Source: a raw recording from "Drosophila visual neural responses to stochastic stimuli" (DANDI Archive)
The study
The authors changed ion channel expression in single cell types of the fly motion-detection circuit to ask how the timing of input signals sets speed tuning. T4 (light edges) and T5 (dark edges) are direction-selective; T4 receives excitation from Mi1 and Tm3 and inhibition from Mi4 and CT1.

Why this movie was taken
It is one of many recordings comparing manipulated flies with genetic controls. This living female overexpresses the potassium channel slowpoke in Mi1; the imaged cells are T4 and T5 in the optic lobe, with GCaMP6f (brighter when calcium rises), by two-photon at 930 nm. Left: fluorescence, fixed contrast. Right: dF/F against each pixel's 25th percentile in the clip, -34.3% (black) to +315.4% (white), dim pixels damped. The clip covers 0 to 59.69 s, the start of a longer recording; 4 raw frames are averaged per frame, about 0.31 s apart assuming 13 Hz (the series header says 3 Hz, taken as an error). Brief events are blurred. The session included isolated bars, but stimulus content and times in this clip are not stored. Stripes or uniform flicker are probably stray stimulus light; black margins or jumps can come from prior motion correction. No scale; orientation may be altered. The clip was not chosen for its content and may be uneventful.

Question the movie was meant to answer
How do T4 and T5 cells respond to visual stimuli when Mi1 overexpresses slowpoke, compared with controls?

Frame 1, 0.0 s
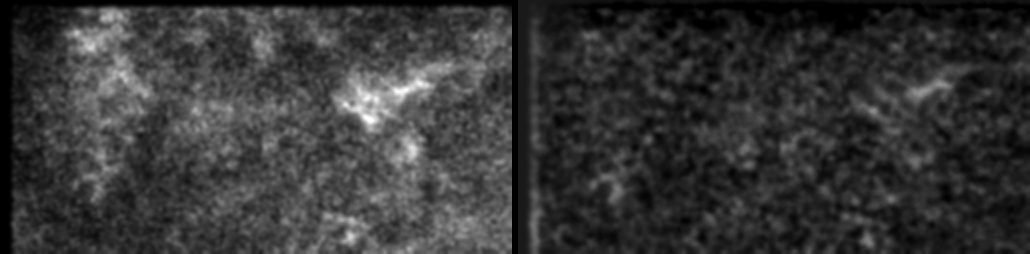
T4 and T5 cells are the fly's first strongly direction-selective neurons. From other work, T4 dendrites lie in the medulla and T5 dendrites in the lobula, and both send axons to four lobula plate layers, each tuned to one direction of motion. A T4 cell compares inputs from neighbouring points in visual space: excitation from Mi1 and Tm3, offset in position and timing from inhibition by Mi4 and CT1. Mi1 here carries extra slowpoke, a calcium- and voltage-activated potassium channel, which should speed its repolarization or damp its depolarization and so alter the timing of T4's excitation. T5 gets its main input from other cells, making it a useful comparison, although both types share GCaMP6f and only their preference for light or dark edges would separate them.

At this moment most of the neuropil is near its low-calcium baseline, with dF/F weak and grainy. The brightest tissue, a branched patch with a thin process, is probably T4/T5 neurites, perhaps axon terminals; its brightness may reflect indicator amount or resting calcium. Calcium appears modestly raised along that process and in a small patch across the field, either a fading response or spontaneous activity. Neither can be tied to a stimulus or cell type yet.

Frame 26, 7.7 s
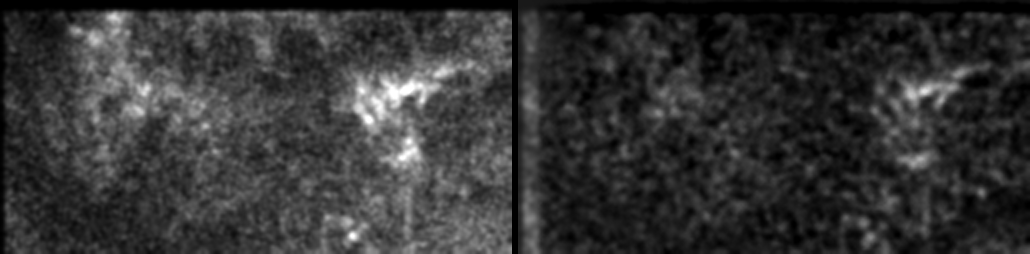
The T4/T5 neurites show no clear, brief calcium response in this interval. Instead, the bright branched arbor and the smaller patch beside it change slowly. Their dF/F is weak at about 1 s, then tends upward by 7.7 s, while the branches become more sharply resolved and a thin neurite extending from the smaller patch comes into view from about 3 s. Neurites do not grow this fast, so the tissue is probably shifting slightly through the focal plane, as the moving image margin also suggests; a modest, sustained calcium rise could add to it. In other work GCaMP6f signals decay within about a second, so a single visual response should rise and fall faster than this.

The small patch of raised signal across the field is gone by 1.5 s, consistent with a fading transient, though noise or movement could explain it. The earlier reading of raised calcium along the process should be held more loosely, since movement could produce it. Nothing here yet reveals slowpoke's effect on T4.

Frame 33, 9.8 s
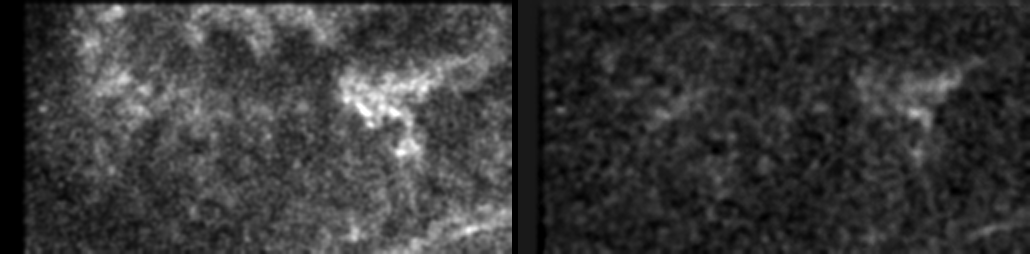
The T4/T5 neurites again show no brief calcium response that can be separated from movement. The brain seems to be moving relative to the imaging plane: from about 8.3 s a slanting fibre bundle emerges below the branched arbor, scalloped tissue across the field sharpens, and the thin neurite descending from the arbor's small patch fades by 9.8 s. The widening margin fits a sideways shift too, but that alone would not bring some structures into view while others blur. The bundle is perhaps a tract of T4/T5 fibres, and the dark bays in the scalloped tissue may be unlabelled cells or other processes.

The arbor stays bright and its dF/F slips only slightly by 9.8 s, so it is still above its clip baseline. A level held for nearly ten seconds is too long for one brief visual response; it suits a plane that contains more of the arbor, or sustained calcium, and these cannot be told apart here. The scalloped tissue brightens with little dF/F. Slowpoke's effect on T4 timing cannot be read here.

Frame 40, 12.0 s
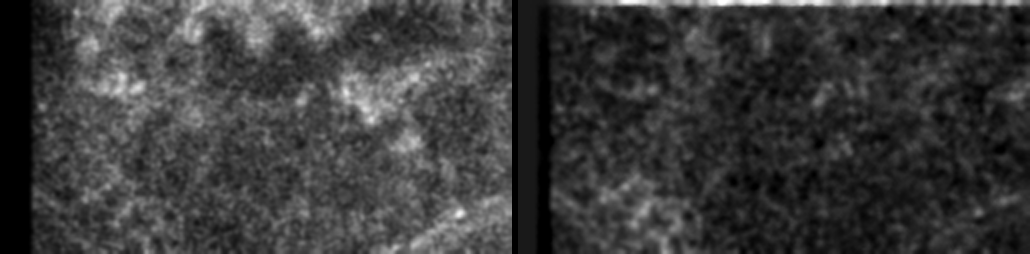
A calcium response probably begins to travel through T4/T5 neurites on the far side of the field, while the branched arbor loses signal through movement. At 11.7 s a compact patch lights up beyond the arbor, on the side away from the fibre bundle. By 12.0 s it is already fading, and a beaded mesh next to it, nearer the bundle, has roughly doubled its raw fluorescence. Fading in one place as the neighbour rises suits successive recruitment across the retinotopic map by a moving bar or edge. Other flies of this dataset, controls included, show a sweep in the same direction at about this time, so a shared stimulus is the likeliest cause. The margin is widening, and some of the detail may still be different neurites entering the plane.

From about 11.1 s the arbor dims and loses its fine branches, and its dF/F sinks toward the noise by 12.0 s. The loss of detail favours displacement, though falling calcium could contribute. Slowpoke's effect remains unreadable.

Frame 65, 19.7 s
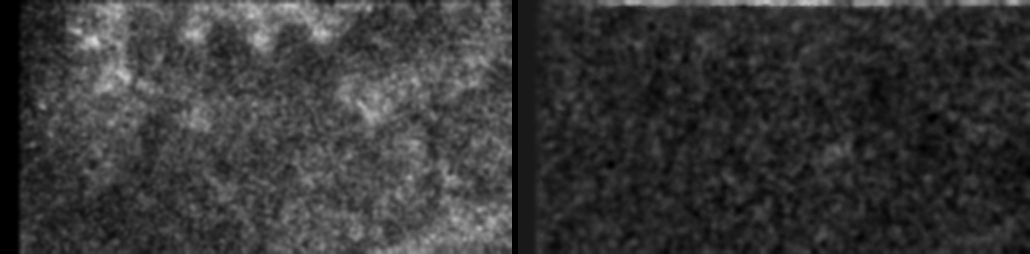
The calcium response finishes crossing the T4/T5 neurites, moving toward the fibre bundle, and the tissue then falls quiet. Bright beads lie farther along at 12.3 s and nearer the bundle by 12.9 s, each group fading in place within about half a second as the next rises. Tissue displacement would not produce such an ordered advance, so calcium entry driven by a moving bar or edge is the better explanation for the mesh of 12.0 s and its successors.

The branched arbor then brightens from about 13.5 s, peaks at 14.5 s in fluorescence and dF/F, and weakens by 16.0 s. Its onset comes when the advancing activity should reach this part of the map, which makes a response in the arbor plausible. The neurite descending from its small neighbouring patch reappears at the same time, though, so movement into focus may add to it.

From 17.2 s dF/F is almost featureless, with only a faint spot beside the arbor at 19.7 s. The arbor keeps dimming and blurring, probably from slow drift. Without stimulus times, this quiet cannot be credited to slowpoke in Mi1.

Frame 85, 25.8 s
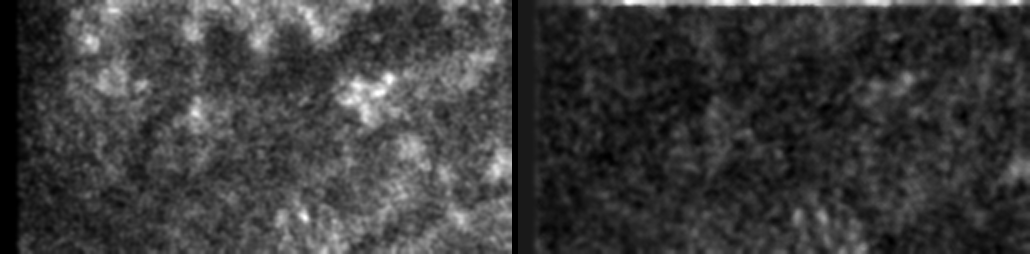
A strong calcium response sweeps through T4/T5 neurites from the far margin toward the fibre bundle. A process at the margin starts to glow at 23.1 s and by 23.7 s is a forked neurite with two swollen segments and a thin tail, far above baseline in fluorescence and dF/F. It keeps about a third of its rise at 24.9 s. Meanwhile new groups light up in turn: a beaded process in mid-field at 24.3 s, a cluster below it at 24.6 s, and a mesh nearer the bundle at 25.2 to 25.5 s. The scalloped tissue keeps its outline, so ordered calcium entry fits better than refocusing.

The direction and pace match the weaker sweep of 11.7 to 13.2 s, and other flies of this dataset, controls included, show a sweep near this time. A bar or edge repeating the same motion is the likeliest cause. At 25.5 to 25.8 s the branched arbor also brightens with a modest dF/F rise, probably as the sweep arrives, though sharper focus may help.

Earlier, two patches between the arbor and the bundle rise at 20.0 to 20.9 s and are gone by 21.8 s, a separate small response. Slowpoke's effect stays unreadable.

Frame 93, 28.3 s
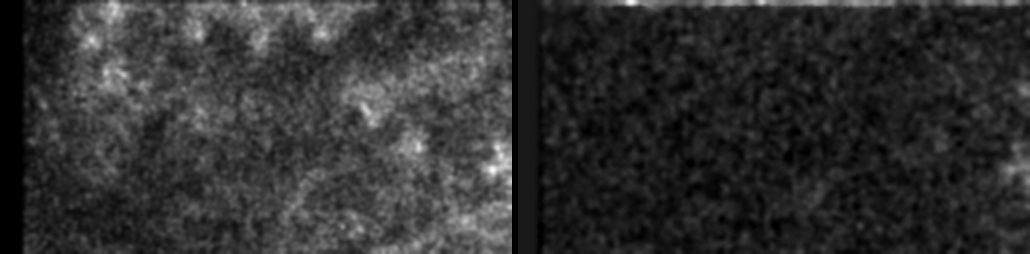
The T4/T5 sweep reaches the side of the field nearest the fibre bundle and ends there. Neurites at the image margin rise from about 25.2 s and are strong by 26.2 s, when activity advancing toward the bundle should arrive. At 26.8 s a small patch in the band of tissue beyond the branched arbor brightens in fluorescence and dF/F; it is only beginning at 26.5 s, weaker at 27.1 s and gone by about 27.7 s, a time course that suits GCaMP6f. The arbor, modestly raised since 25.5 s, declines over the next two seconds.

Unlike the patches crossed earlier, the margin neurites stay raised through 28.3 s while their outline changes. Repeated or sustained calcium entry would explain this, perhaps from a stimulus that lingers at their part of the map, and slow movement into view could add to it. The arbor loses most of its upper branches by 28.3 s, probably through both calcium decline and drift. Slowpoke's effect remains unreadable.

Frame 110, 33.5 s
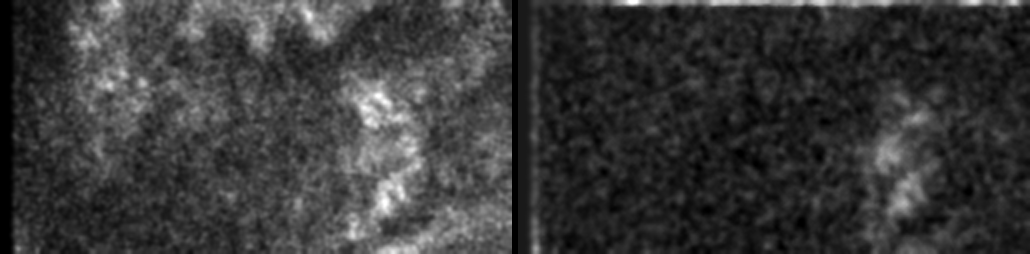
A strip of T4/T5 neurites between the branched arbor and the fibre bundle abruptly brightens at 33.5 s, in both fluorescence and dF/F, after showing nothing above noise at 32.6 s. The scalloped tissue hardly changes, so near-simultaneous calcium entry into several neighbouring neurites is plausible. Visual space is mapped across this neuropil, so an elongated stimulus could recruit such a strip, but that is a guess. The image margin also narrows at this moment and new looping detail appears beside the arbor, so displacement could contribute or explain it. A fade in place within about a second would favour calcium.

Before this, neurites at the opposite margin stay raised until 31.7 s, brightest and most compact around 30.8 s, and are gone by 32.6 s. With the arbor fairly steady, repeated or sustained calcium entry gains some support, though slow drift remains possible. Slowpoke's effect on T4 is still unreadable.

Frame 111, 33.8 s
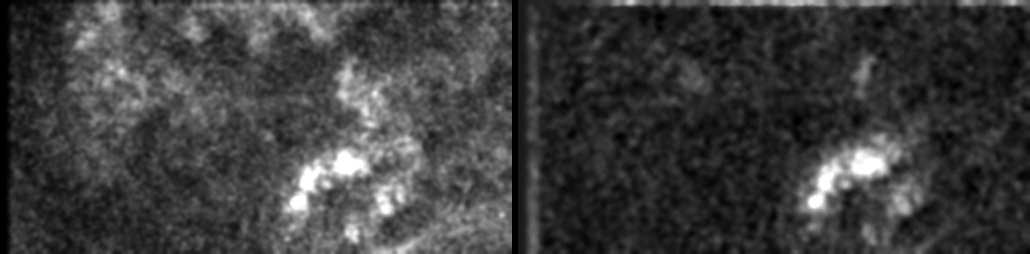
A beaded chain of T4 or T5 neurites gives the strongest calcium response so far. Its swellings approach or reach the top of the dF/F scale at 33.8 s, in a place that was near baseline 0.3 s earlier, and they are equally conspicuous in raw fluorescence. The beads are probably axonal varicosities or a row of neighbouring terminals, where voltage-gated calcium entry would be concentrated.

The chain joins the strip that brightened at 33.5 s, whose lower patch stays raised in place. This supports the strip as a real response and suggests that activity recruited adjacent neurites within one averaged frame. A stimulus edge moving across the retinotopic map could do this, but so could staggered responses to one stimulus. The margin narrows again and the branched arbor changes shape, so some displacement contributes, yet the scalloped tissue changes little, making calcium the better main explanation. Without cell type or stimulus time, this strong response says nothing yet about slowpoke in Mi1.

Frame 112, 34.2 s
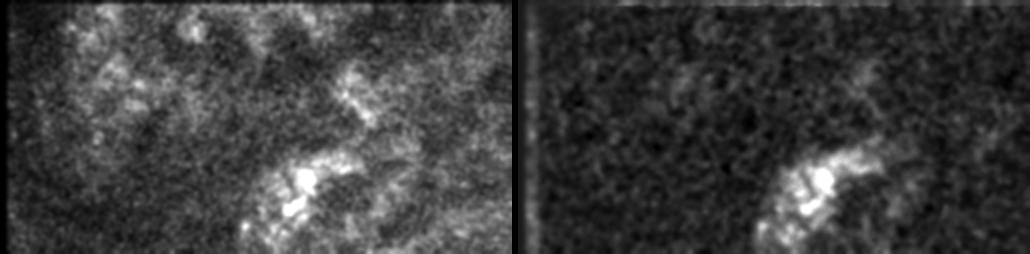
The calcium response is travelling through the T4/T5 neurites, with each group rising and then fading as its neighbours take over. The patch nearest the fibre bundle, active at 33.5 and 33.8 s, keeps a little under half of its rise at 34.2 s. The large swelling in the chain has dropped to a dimmer curved band, with more than half of its rise left, while the middle swelling stays near the top of the scale in almost the same place. On the far side, neurites that were close to baseline at 33.8 s now form a bright mesh reaching the image margin.

This fade in place is the test I set at 33.5 s, and it favours calcium. The branched arbor barely shifts, so sideways movement cannot explain the advance, though some focal change may alter fine detail. A bar or edge crossing the retinotopic map is the likeliest cause, since neighbouring cells would be driven in turn; spreading spontaneous activity is less likely. The direction is opposite to the sweeps near 12 and 24 s. Cell type and stimulus speed remain unknown, so slowpoke's effect on timing cannot be read.

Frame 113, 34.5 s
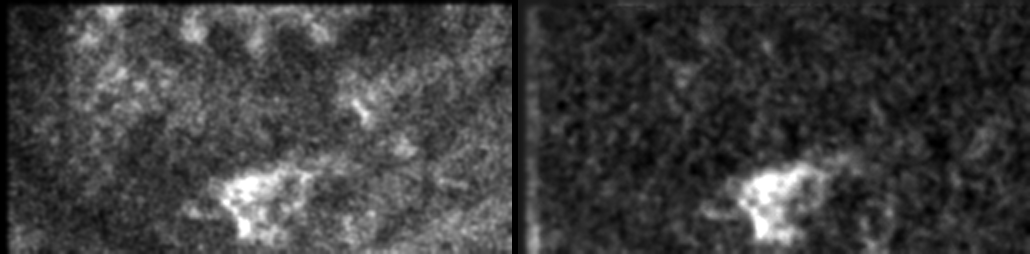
The calcium response keeps moving through neighbouring T4/T5 neurites, away from the fibre bundle, as earlier members of the group fall silent. The swelling that was near the top of the dF/F scale at 34.2 s has lost more than half of its rise, and the band leading back toward the bundle is a faint trail. Beyond them, neurites that were weak or moderate form a compact, near-saturated mesh, with a short, weakly active process just ahead.

The scalloped tissue and the arbor's surviving branch hold their positions, so the bright group has not simply slid sideways. That strengthens the idea of successive recruitment across the retinotopic map, probably by a moving bar or edge. The swelling's decay is within what GCaMP6f allows: its slow calcium dissociation runs at roughly 1 to 5 per second at 20 °C (PMC5138832), so a fall of half or more in 0.3 s needs no focal shift. The arbor loses its upper branches at the same time, so a small shift may add to fine detail. The pace of the wave follows the stimulus, so it does not reveal slowpoke's effect in Mi1.

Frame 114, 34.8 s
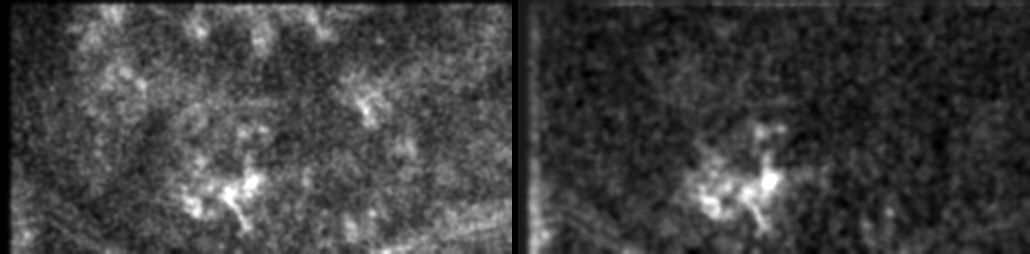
The calcium response has moved on again through the T4/T5 neurites and is now breaking up. The short, weakly active process that lay just ahead of the mesh at 34.5 s has become part of a strongly raised cluster, also bright in raw fluorescence, while the trail toward the fibre bundle is lost in noise. Recruitment away from the bundle has therefore continued for about a second, as a bar or edge crossing the retinotopic map would predict.

The near-saturated mesh is reduced to a few swellings, one still very bright, joined to a thin tail and to a fine process reaching toward small raised spots. The swellings are probably varicosities that keep high calcium while their neighbours clear it, or that were recruited slightly later. The fibre bundle reappears sharply and the branched arbor changes shape, so a small focal shift may alter fine branches, but most of the surrounding tissue holds its pattern and the overall remodelling follows the advancing front. Slowpoke's effect on timing stays unreadable.

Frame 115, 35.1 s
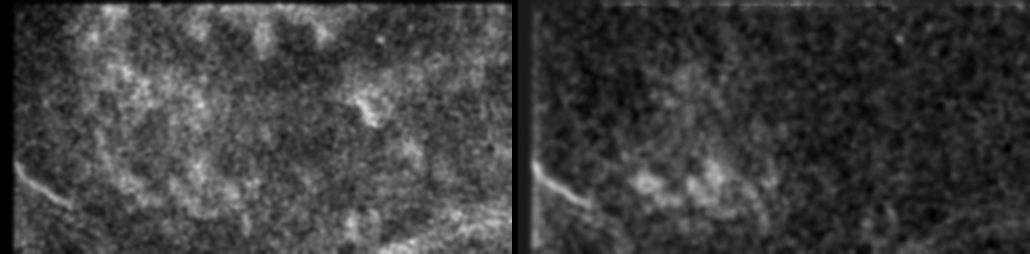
The T4/T5 calcium response is fading where it was strongest while its front advances to the far image margin. The near-saturated swelling has lost about two thirds of its rise within 0.3 s, and its thin tail and fine upward process have almost vanished. Moderate, diffuse patches lie ahead of it, one of them in tissue where dF/F was much lower at 34.8 s. Farther along, at the margin, a thin, straight neurite becomes strongly raised in both fluorescence and dF/F. It runs along faint fibres already present at 34.8 s, so it is probably an axon or connecting neurite carrying calcium, and it fits continued recruitment by a moving bar or edge.

The loss at the swelling is steep but close to that of earlier members of the wave, each of which lost roughly half to two thirds of its rise in one averaged frame, so GCaMP6f clearance after a brief input can explain it. A small focal change may still hide the finest branches. The advance has kept a nearly constant pace across the field, which suits a stimulus moving at constant speed and says nothing about slowpoke.

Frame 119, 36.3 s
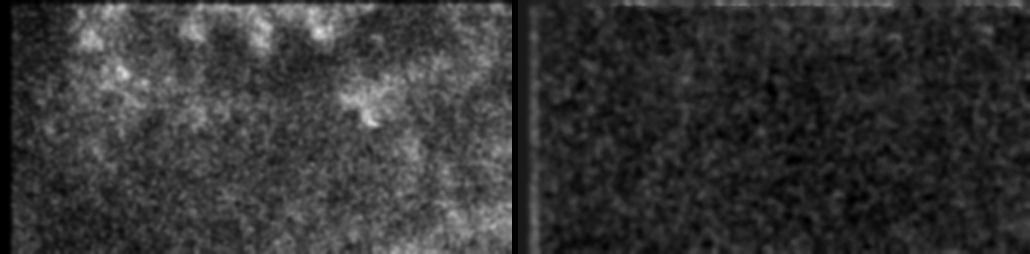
The T4/T5 calcium response ends here, and the neurites that carried it return to baseline. By 35.4 s the bright patches are reduced to a few weak fragments, and the straight neurite at the margin has dimmed in its original position; by 35.7 s almost nothing rises above noise, and dF/F stays flat through 36.3 s. The scalloped tissue and the arbor's lower branch keep their pattern, so the imaging plane has not been lost. Calcium clearance is the likeliest cause, as a bar or edge left the part of visual space imaged: the front had reached the far margin by 35.1 to 35.4 s and had nowhere further to go within the field.

The episode lasted about two seconds across the group, though each site was bright for only about half to one second. It ran through tissue partly separate from that used by the opposite sweeps near 12 and 24 s. Since T4/T5 axons tuned to different directions end in different lobula plate layers (PMC7069908), this fits direction-selective terminals in two layers. Without stimulus timing or cell type, the duration says nothing about slowpoke in Mi1.

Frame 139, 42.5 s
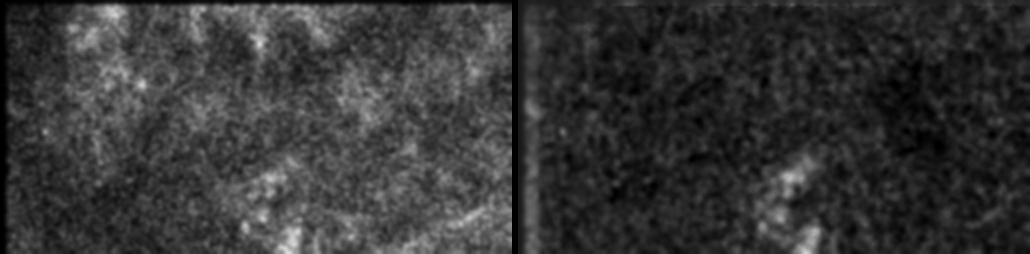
A new local calcium response is probably starting in a cluster of T4 or T5 neurites after about five seconds of near-silence. dF/F stays close to flat from 36.3 s to 39.4 s. A faint patch appears at 41.5 s, and by 42.5 s it has become a beaded group reaching the image margin, raised in raw fluorescence too. The beads are probably varicosities or neighbouring terminals. The scalloped tissue keeps its outline, which favours calcium entry, and recruitment of adjacent neurites recalls the start of the 33.5 s episode, perhaps by another bar or edge.

Focus is also changing: the fibre bundle sharpens from 40.3 s while the branched arbor blurs and its dF/F falls slightly below its surroundings, so displacement may add to the rise. Separately, a short process at another margin is raised at 40.3 s and gone by 41.5 s, either a transient or a brief pass through focus. Slowpoke's effect remains unreadable.

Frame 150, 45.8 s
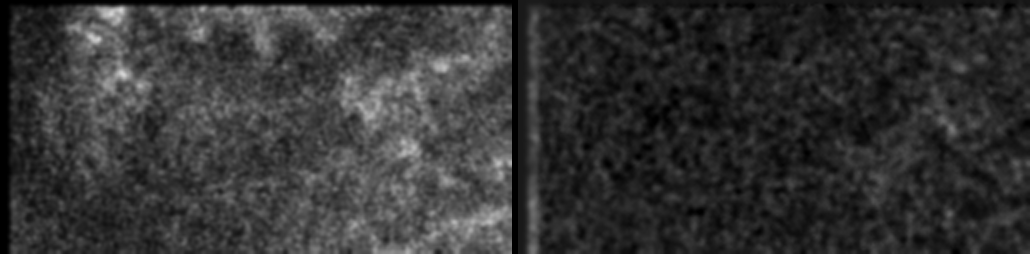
The calcium response in the T4/T5 cluster peaks and then fades in place, which supports the reading of 42.5 s as real activity. The beads nearest the branched arbor weaken first, from about 43.1 s. Of the two swellings at the image margin, one is brightest at 42.8 s and the other at about 43.7 s. By then a thin, beaded, curved process runs from them toward the arbor, probably a connecting neurite carrying calcium between varicosities, or a row of processes from neighbouring cells; its end nearest the arbor peaks last, at about 44.0 s. One swelling has lost more than half of its signal by 44.3 s, but the other still keeps about two thirds then and nearly half at 45.2 s before reaching baseline by 45.8 s.

Activity lasting several seconds in almost the same place differs from the sweep of 33.5 s, in which each site was bright for about a second or less. A stimulus that stays over, or moves along, one part of the map would fit better than one crossing it. The arbor regains its upper branch by 45.8 s with only faint dF/F, probably from focus. Slowpoke's effect remains unreadable.

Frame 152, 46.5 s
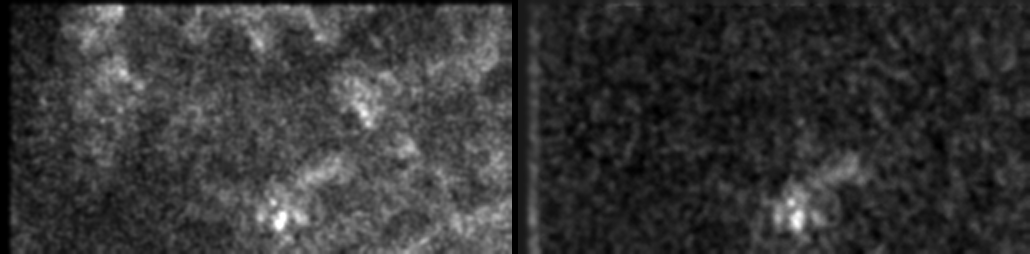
A new group of T4 or T5 neurites probably begins a calcium response here, with activity moving from one set to its neighbours. At 46.2 s, tissue between the branched arbor and the fibre bundle, flat at 45.8 s, forms a raised arc around a dark space, perhaps an unlabelled cell or process. By 46.5 s the arc has weakened to a broad band, while a tight cluster of beads, farther from the bundle and barely raised before, becomes strong in both fluorescence and dF/F. The beads are probably varicosities or neighbouring terminals.

Recruitment away from the bundle, with decay behind it, recalls the 33.5 s episode, so a bar or edge crossing the retinotopic map is again a plausible cause. The arbor and scalloped tissue sharpen at 46.2 s, so refocusing may exaggerate the onset, but both then hold roughly steady as the beads brighten, which favours calcium. Two averaged frames cannot give a reliable speed, so slowpoke's effect remains unreadable.

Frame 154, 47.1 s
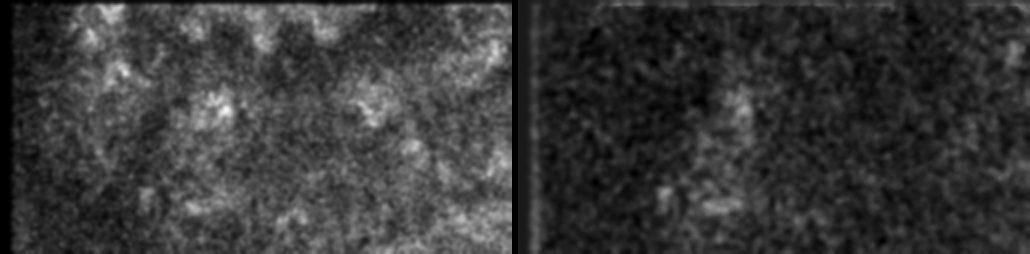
The calcium response keeps moving through neighbouring T4/T5 neurites, away from the fibre bundle, but it becomes weaker and more spread out. The strong beads of 46.5 s keep a little under half of their rise at 46.8 s, when a diffuse patch has extended past them. By 47.1 s the activity is mostly a broken strip still farther from the bundle, running from a bright patch level with the branched arbor down to a short band, with a small separate spot ahead.

Four successive frames with recruitment in one direction strengthen the case for a bar or edge crossing the retinotopic map, and the elongated strip would suit such a stimulus. The direction and pace are close to those of the 33.5 s sweep. The beads fade at the rate seen there, which GCaMP6f clearance can explain. The patch level with the arbor nearly doubles in fluorescence from one frame to the next, so calcium entry is more likely than refocusing, although its dF/F is only moderate. Slowpoke's effect remains unreadable.

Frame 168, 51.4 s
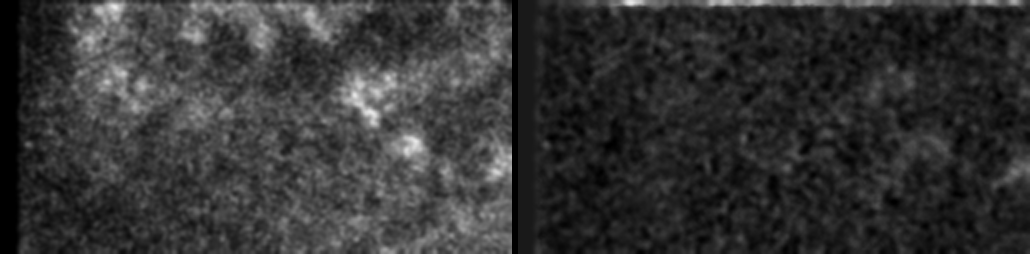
The travelling T4/T5 response that began at 46.2 s fades and reaches the far margin weakly, and activity is then confined to a few neurites. The broken strip declines over 47.4 to 47.7 s at a pace that suits calcium clearance. At 48.0 to 48.3 s a small process lights up at the far margin, near where the 23.7 s sweep started, about when an advance at this pace should arrive; it is gone by 48.6 s.

A short forked process near the arbor's small neighbouring patch is faintly raised at 47.7 to 48.6 s. It is clearest in dF/F and fluorescence at 49.2 s, declines through 49.8 s and is gone by 51.1 s. This is probably a modest calcium response in a branching neurite, but slow passage through focus is a real alternative: the tissue shifts from 49.5 s and detail below the arbor is lost.

Neurites at the image margin beyond the arbor's upper branch stay raised from about 47 to 50.5 s, perhaps sustained activity, though less reliable because the tissue moves. By 51.4 s the arbor and patch are bright with little dF/F, which suggests refocusing. Slowpoke's effect remains unreadable.

